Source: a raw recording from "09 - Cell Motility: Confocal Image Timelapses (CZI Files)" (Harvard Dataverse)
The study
Live cells with a constitutive red reporter were imaged hourly in hydrogels (3D culture inferred) to track motility. Species, cell type and gel composition are not stated. Conditions are Control, Stiff and CondMed (inferred: untreated, stiffened gel, conditioned medium), each with three gels and three fields per gel, in four sessions.

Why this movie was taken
It is one recording of this routine set, not chosen for any event: CondMed, gel 3, field 1, last session. Two panels show the same 639 µm field (1.07 µm/pixel). Left, grey: red reporter, maximum projection of 27 planes (nominal step 5.67 µm). Right: the same signal in red over middle-plane brightfield, used to track gel drift. Ten frames, 1 h apart, labelled hours 65-74 (file clocks suggest up to 1 h earlier); hour 0 and treatment timing and dose are unknown. Drift in xy and focus is uncorrected, so shared motion is gel or stage drift, and brightness can change as cells enter or leave the imaged depth. Objects without red may lie outside that depth. The brightest parts saturate. Large round outlines are unidentified.

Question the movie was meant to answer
Do individual cells move or change shape over these 9 h, once motion shared by the whole field is discounted?

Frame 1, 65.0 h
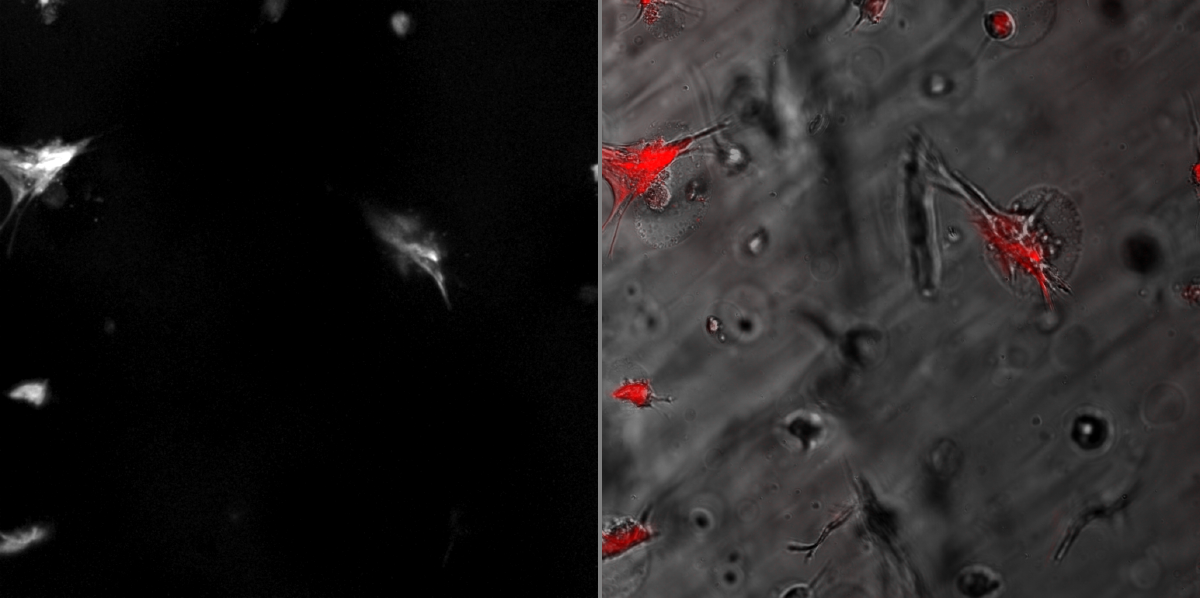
The system is a sparse population of living cells held in a hydrogel, probably in 3D, where a spread cell usually advances by extending protrusions, gripping the matrix, pulling with actomyosin and freeing its rear. Protrusion and travel can come apart: fibroblasts in fibrin gels extend and retract processes while the body does not move [PMC4623072], and tumour cells in nanoporous gels cycle protrusions before they migrate, mostly failing to travel where the gel cannot be permanently deformed [PMC6175826]. Conditioned medium, the inferred treatment, could supply secreted factors that alter this behaviour. The recording asks whether each cell moves or reshapes independently of gel drift.

At 65 h the cells are already in mixed states. The large reporter-positive cell at the left edge is spread, with tapering arms and bright streaks that suggest tension along its long axis. The central cell is elongated and branched: besides its reporter-bright tail, a fan of fine processes with little reporter spreads beside the tail, and long processes leave the opposite end. A smaller cell below the left-edge one has a compact body and short, thin processes, and a cell near the top is rounded, so spreading is not uniform. Both large cells lie against round, granule-rimmed outlines, perhaps cavities or remnants of an earlier cell mass; their identity is unknown. Branched forms with little or no reporter may be cells outside the imaged depth. Shape shows past spreading, but one frame cannot show present motility.

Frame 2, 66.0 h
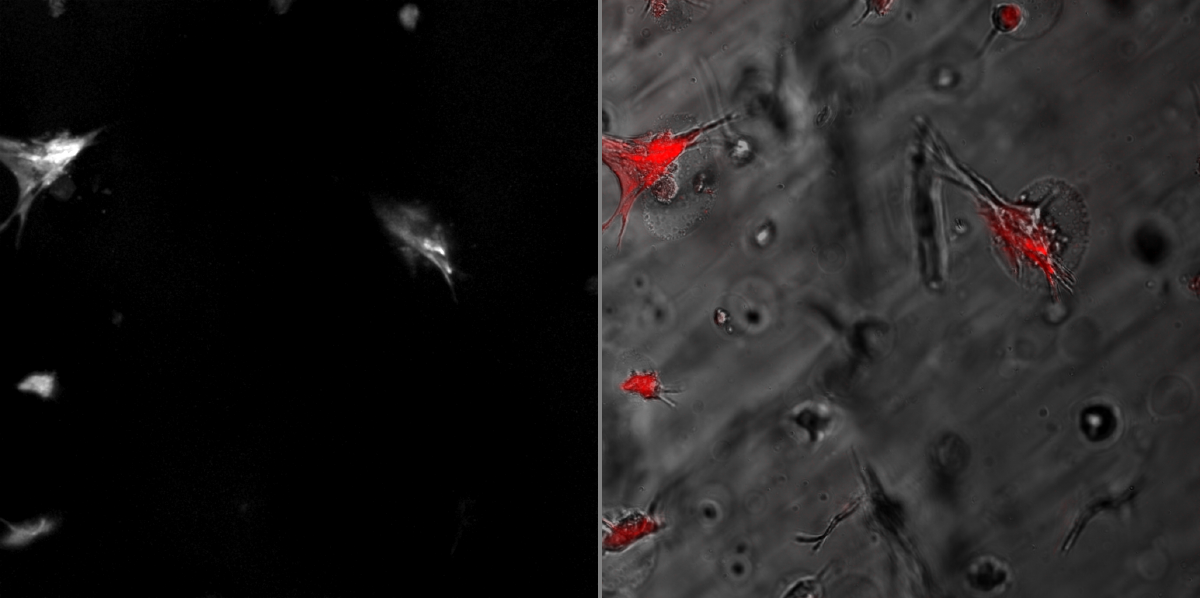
Over this hour the cells reshape slightly while their bodies stay in place in the gel. Every cell shifts by about 12 µm in the same direction, and so do the round outlines and reporter-negative spheres, so this is gel or stage drift and not migration.

With that discounted, the left-edge cell changes most clearly. At 65 h its two lower arms run side by side with a gap between them for much of their length; now their shafts have come together, so that they part only near their ends as a fork. The cell has probably drawn the arms into one trunk or spread a sheet of cytoplasm between them, although overlap in the projection would look similar.

In the central cell, the reporter near the end against the round outline goes from one bright patch with a tail to two or more separate streaks, while the tail tip moves only with the drift. The cell is probably rearranging its cytoplasm around existing adhesions, although a small focus change could also redistribute the signal. The fan of fine processes beside the tail persists.

The compact cell keeps its two thin processes at similar length. The lower one is sharper and the upper one softer than before, as expected if each tilts slightly through the brightfield plane. Held bodies fit anchored cells, but one interval cannot show whether the matrix restrains them.

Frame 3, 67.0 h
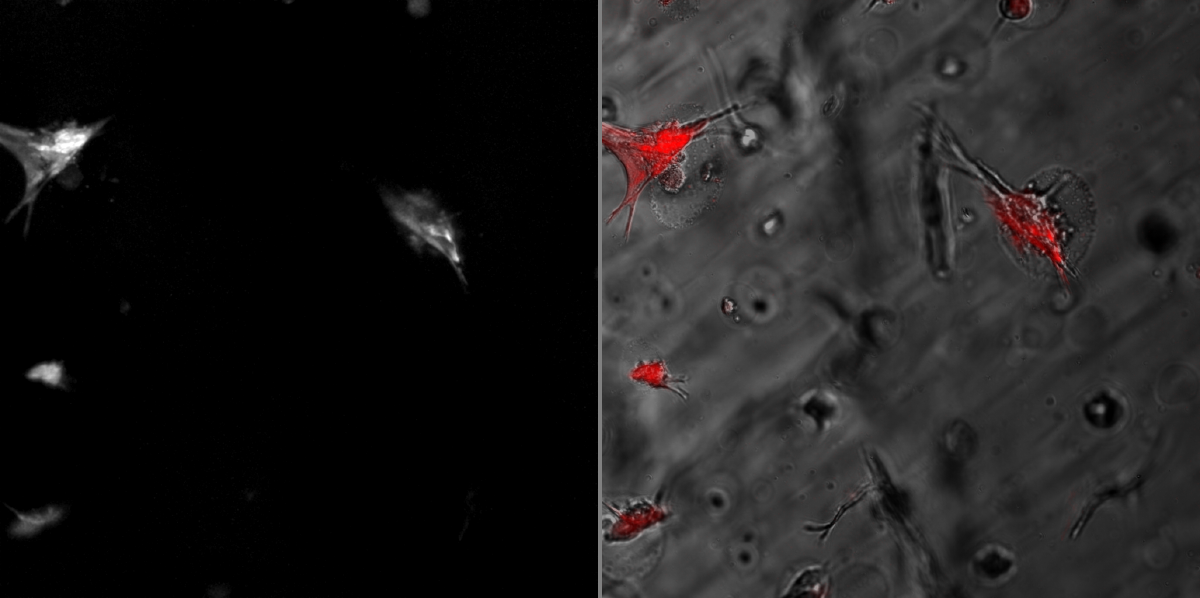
The cells hold their positions while the central cell thins out the fan of fine processes beside its tail. The whole field shifts by about 14 µm in the same direction, reporter-negative spheres included, so that displacement is drift and not migration. With it removed, the fan is down to one or two sharp processes from several, and the faint reporter among them has faded. The cell has probably withdrawn some of these side processes, although processes that tilt out of the brightfield plane would also fade. The tail itself stays within a few micrometres of where drift would carry it, and the separate streaks inside the cell persist, dimmer and finer, which makes internal reorganization more plausible than a brief focus artefact.

The compact cell's body has not travelled. Its lower process appears about 5 µm longer and its neighbour slightly shorter, but a blurred lower process already ended near the same place at 65 h, so a change of tilt explains this as well as growth.

The left-edge cell's forked lower arm only drifts, consistent with an established adhesion.

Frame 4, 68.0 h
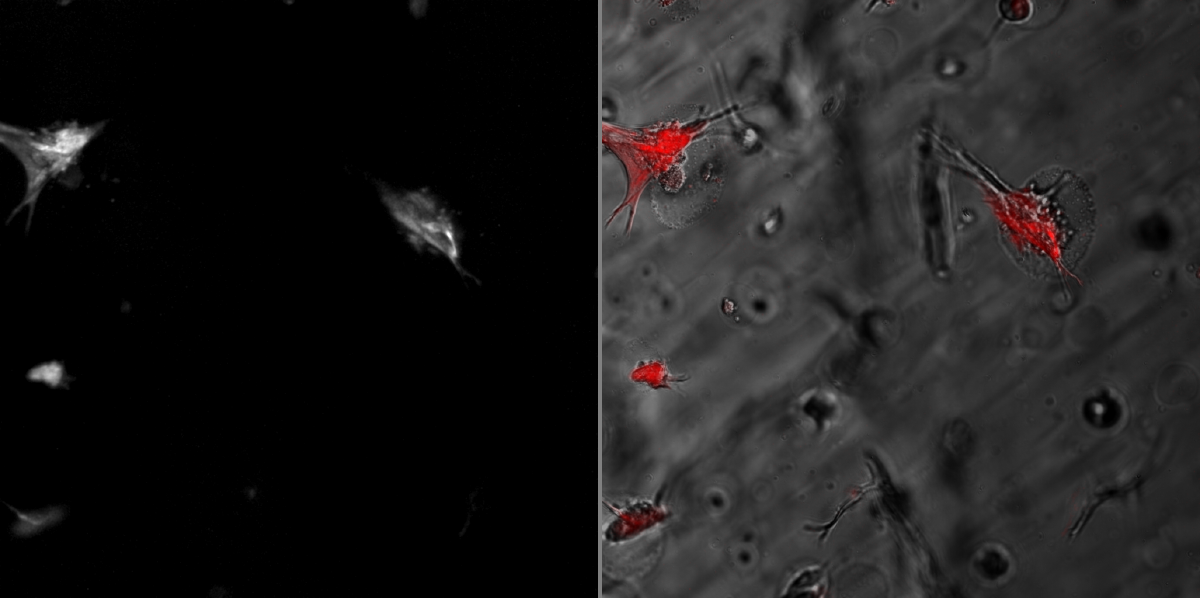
The central cell is remodelling its tail, and this hour shows it more clearly because the gel barely shifts. Its tail is now forked: a reporter-positive branch ends about 15 µm to the side of the old tip, while the old tail is fainter but still reaches out in brightfield. The side branch lies where the fan of fine, reporter-poor processes lay, and the rest of that fan is gone. The cell has therefore probably kept one existing side process and filled it with cytoplasm while withdrawing its neighbours, although regrowth along the same path, or a process tilting into focus, is possible. The end of the body from which the tail leaves also draws in by about 5 µm, while the round outline beside it is fixed, so contraction reaches past the thin processes into the cell end itself.

The compact cell's lower process nearly vanishes in brightfield, but a blurred trace still runs along the same line to almost the same tip, while its neighbour stays sharp. That process has more likely bent or thinned out of the brightfield plane than retracted.

The left-edge cell's fork persists. Its inner branch and its upper arm, on the side facing the round outline, carry reporter several micrometres less far. A faint reporter spot on the lower branched form supports the idea that it is a cell mostly outside the imaged depth.

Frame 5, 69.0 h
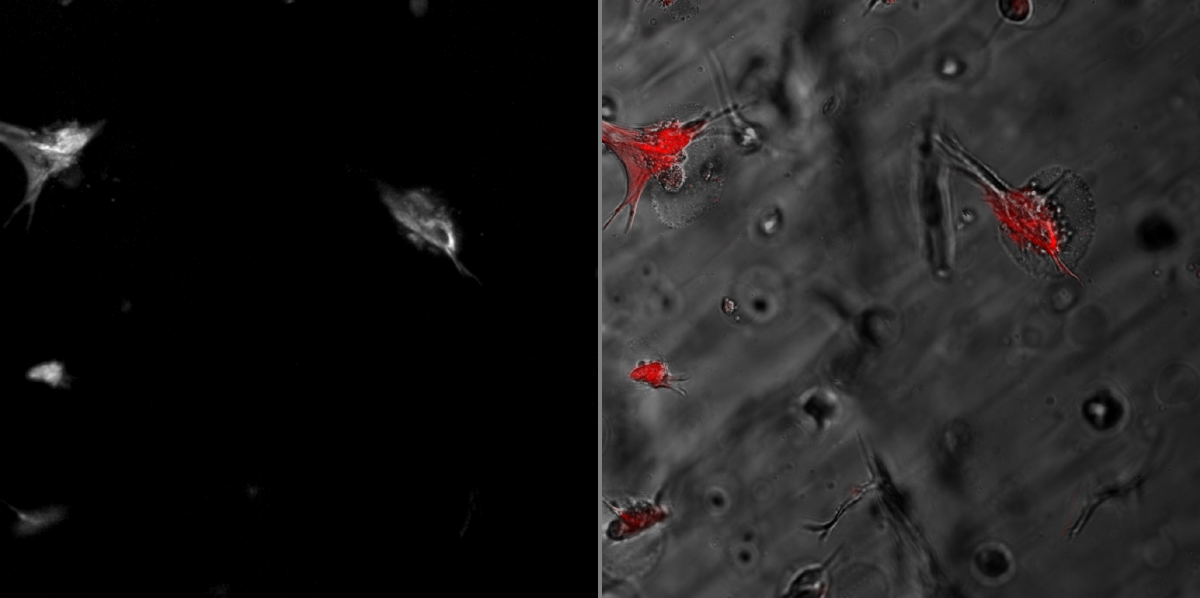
The central cell withdraws the older of its two tail branches and draws in the end of its body, with the gel shifting by less than 1 µm. In both reporter and brightfield the old tail is reduced to short stubs near its root, a loss of some 25 µm in brightfield, and the surviving tail ends at the previous side-branch tip. The cell has thus switched its reach from one path to another, probably as grip on the old branch failed. The end of the body at the tail's root lies about 5 µm farther in, against a fixed round outline, while the opposite flank holds. Beside that root, the separate reporter streaks now form a rim around an oval, reporter-poor region, perhaps a vacuole or the nucleus, indicating further internal rearrangement.

The compact cell's lower process is sharp again along the same line and to nearly the same tip as at 67 h, as expected of a process that has bent back into the brightfield plane, while its neighbour is unchanged.

The left-edge cell holds its fork, but the outer branch carries reporter about 3 µm farther and the inner branch slightly less far. The established arm is therefore held at its trunk while its tips are still adjusted.

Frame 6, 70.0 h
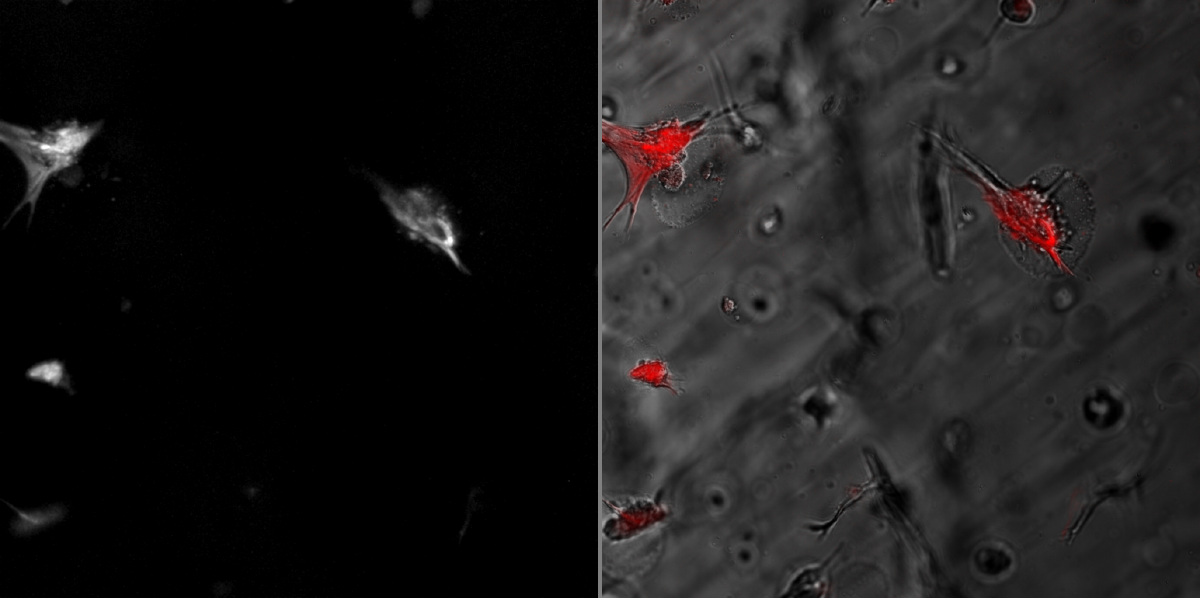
The central cell pulls in the outer part of its tail. Spheres and most cell outlines are still, so drift is negligible, yet the tail tip lies about 15 µm closer to the body and the remaining shaft is roughly two to three times brighter. The shortening appears in brightfield as well as reporter, which argues against a tip that merely dimmed. The fine tip probably lost its grip, and actomyosin drew cytoplasm back into the shaft. The end of the body at the tail's root also lies about 3 µm farther in, continuing the slow withdrawal of this side of the cell. The reporter rim around the oval region persists, so last hour's rearrangement was not momentary.

At its opposite end, reporter reaches farther along the long process, perhaps by extension or inflow. Faint signal also rises in other cells, however, so a small depth or brightness change could reveal it.

The compact cell's lower process now carries a distinct lobe of reporter. Because the reporter image spans the imaged depth, bending out of one plane cannot explain it, and cytoplasm has probably flowed into the process; its neighbour looks softer. The left-edge cell keeps its fork, with the outer branch about 2 µm longer and the inner one slightly shorter. Processes keep changing while the cells stay anchored elsewhere.

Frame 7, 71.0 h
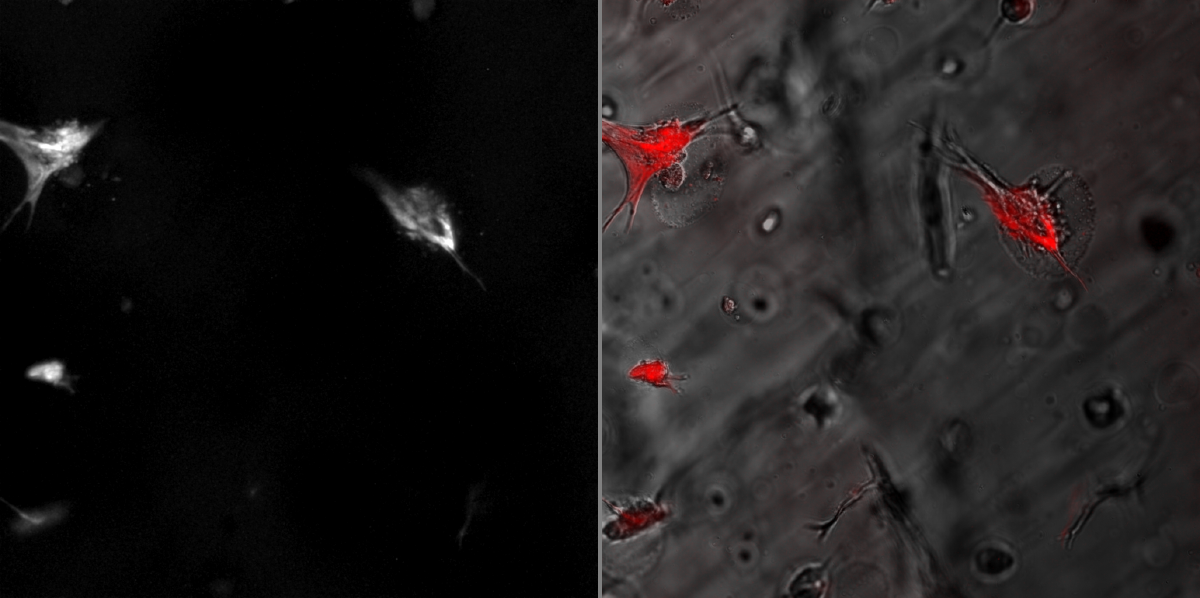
The central cell sends its tail out again, reversing last hour's withdrawal, and the end of its body holds for this hour. The gel is nearly still, yet the tip lies about 25 µm farther out than at 70 h, some 8 µm beyond where it had reached before it shortened; brightfield shows the same thin process. The bright shaft is now a dim thread, with reporter concentrated at its root. The cell has probably extended a slender protrusion along the same path through the gel, with bulk cytoplasm remaining at the base. Background signal is slightly higher, which could expose a faint tip, but would not dim the shaft. The rim persists around a narrower reporter-poor region. This quick return makes last hour's tip shortening look like part of a probing cycle. In other gels such cycles can either precede migration [PMC6175826] or go on without it [PMC4623072], so the cycle alone does not show which applies here.

The compact cell's upper process now carries visible reporter and looks several micrometres longer, beside a maintained lower one. The left-edge cell keeps its forked arm, the outer branch another 3 µm or so longer. Fainter processes elsewhere, including the central cell's opposite end, cannot be separated from the brighter background.

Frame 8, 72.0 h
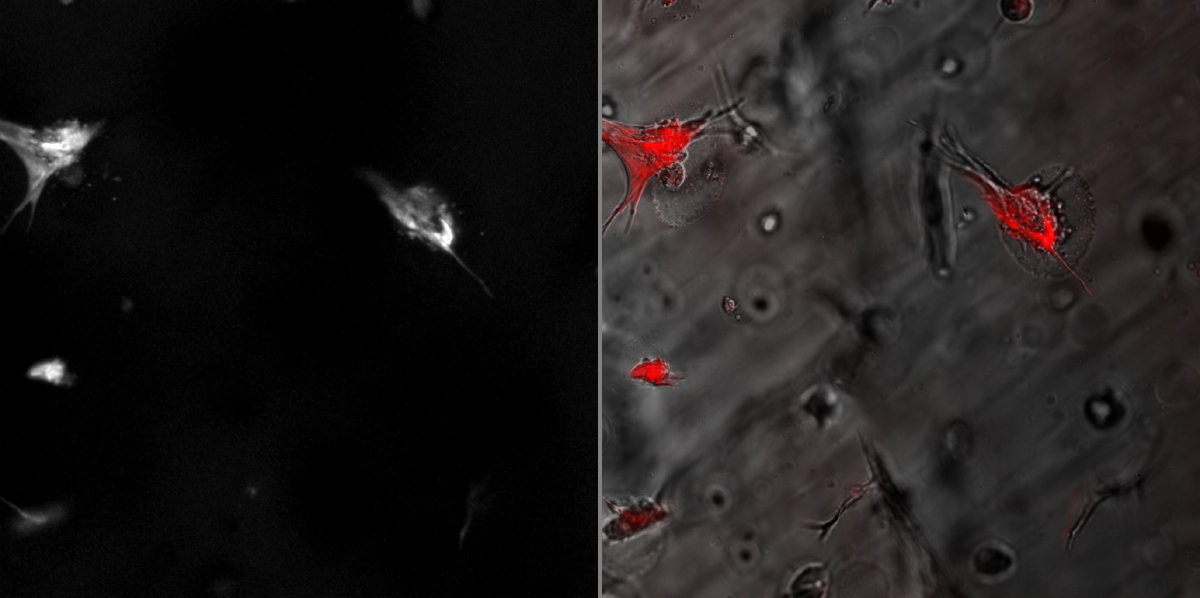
The central cell keeps extending its tail, but more slowly than last hour, while the end of its body draws back. The reporter-positive speck beside the cell and the left-edge cell's round outline barely shift, so drift is negligible. The tail tip advances about 9 µm, against 25 µm before, as a thin, nearly straight thread with a slight bend near its end, and brightfield shows the same advance. Two successive advances favour sustained outgrowth along one path, although recovery from the earlier withdrawal remains possible. At the tail's root, the cell end changes from a tapered point to a rounded, bright crescent around the reporter-poor region and lies about 4 µm farther from the tip. Cytoplasm has probably gathered in the body rather than following the tip, so the tail lengthens at both its ends: the cell is reaching outward while its bulk retreats.

The compact cell's two processes both look shorter, by roughly 5-10 µm, and the lower one lies closer to its neighbour, while its body does not move. The lower process's reporter lobe has also pulled in, so this is probably true withdrawal or swinging, though bending could contribute to the brightfield change. The left-edge cell's fork persists, its outer branch again slightly longer, so probing differs between cells.

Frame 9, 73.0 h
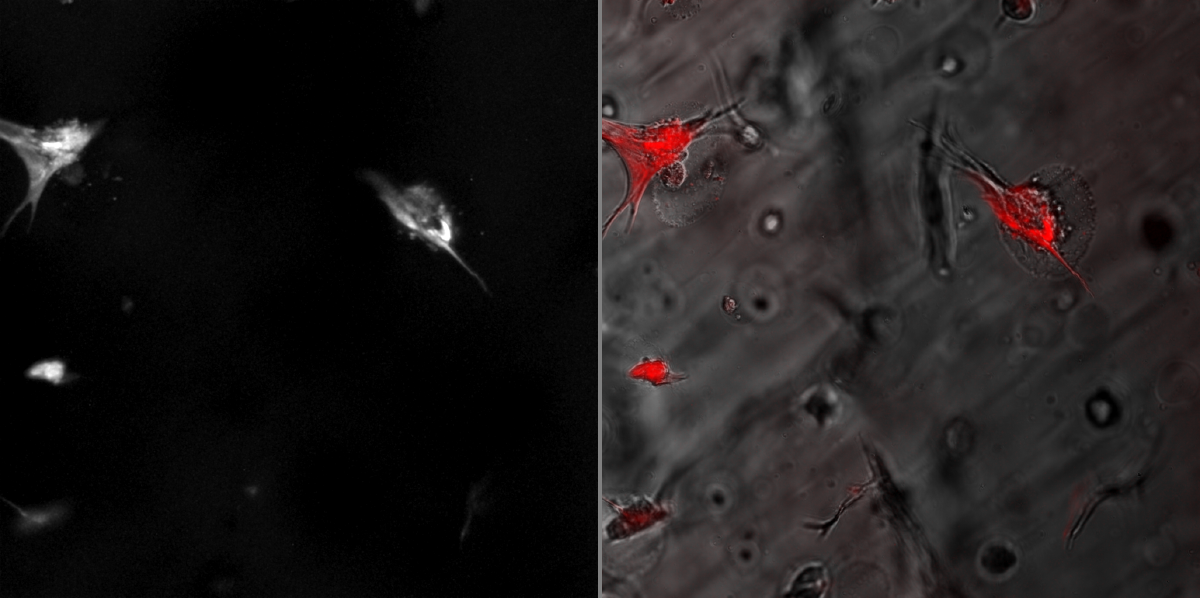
The central cell stops extending its tail and appears to fill the thread already laid down. Nearby reporter-positive specks do not move, so drift is negligible. The tip stays within about 2 µm of its previous position after advances of about 25 and 9 µm, while the shaft becomes nearly twice as bright, far more than the other cells or the background change. Reporter along the cell's lower flank now forms a smoother band leading into that shaft, and the crescent at its root is narrower but still bright. Cytoplasm is probably entering the stalled protrusion. A bright shaft accompanied a shortened tail at 70 h and a full-length one now, so brightness alone does not follow length or predict the next move. The end of the body draws in by another 2 µm or so.

A straight process that this cell has held across the round outline since 65 h, with little reporter, now fades in brightfield along its whole length. The outline beside it stays sharp, so the focal plane has not shifted; the process is probably thinning or bending away.

The compact cell's longer process regains roughly 5 µm, too little to separate from bending or focus, and its body stays put. The left-edge cell keeps its fork and internal streaks, consistent with lasting anchorage.

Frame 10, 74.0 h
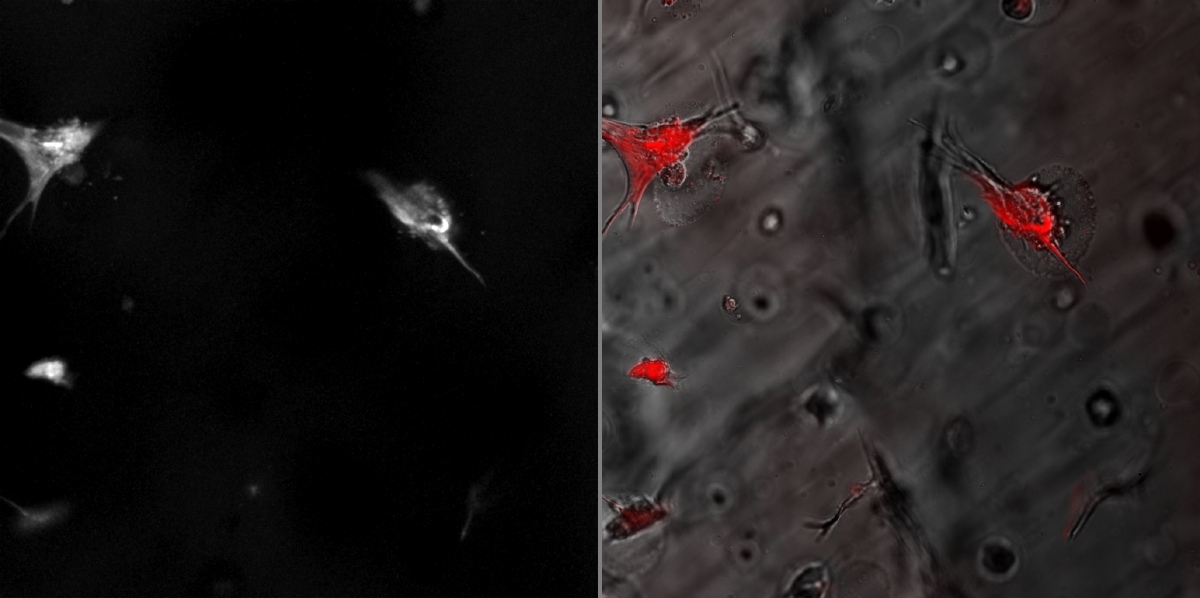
The central cell starts drawing its tail back and loses a second process. Nearby reporter-positive specks stay put, so drift is negligible, yet the tip lies about 10 µm closer to the body, in brightfield as well as reporter, and the outer shaft is brighter. Actomyosin is probably pulling a weakly attached tip inward, and last hour's filling may have marked the start of it. The process across the round outline is now only a stub near the body, probably withdrawn, although it could have left the brightfield plane. The end of the body at the tail's root draws in by about 4 µm; the crescent there curls more fully around a small reporter-poor region, and the flank band breaks into a short fringe.

The compact cell's two processes splay apart, the lower one now shorter, broader and carrying reporter; bending could contribute. The left-edge cell keeps its fork.

Across the recording, then, these cells repeatedly extend and withdraw processes. The compact cell's body does not move, but the tail-side end of the central cell has drawn in by about 20 µm since 67 h and its reporter has shifted about 12 µm toward the long process. Its opposite flank has held, so this is a cell shortening at one end, perhaps an early step of travel, and not yet clear migration. Whether conditioned medium or matrix confinement produces this cannot be judged from this field alone.

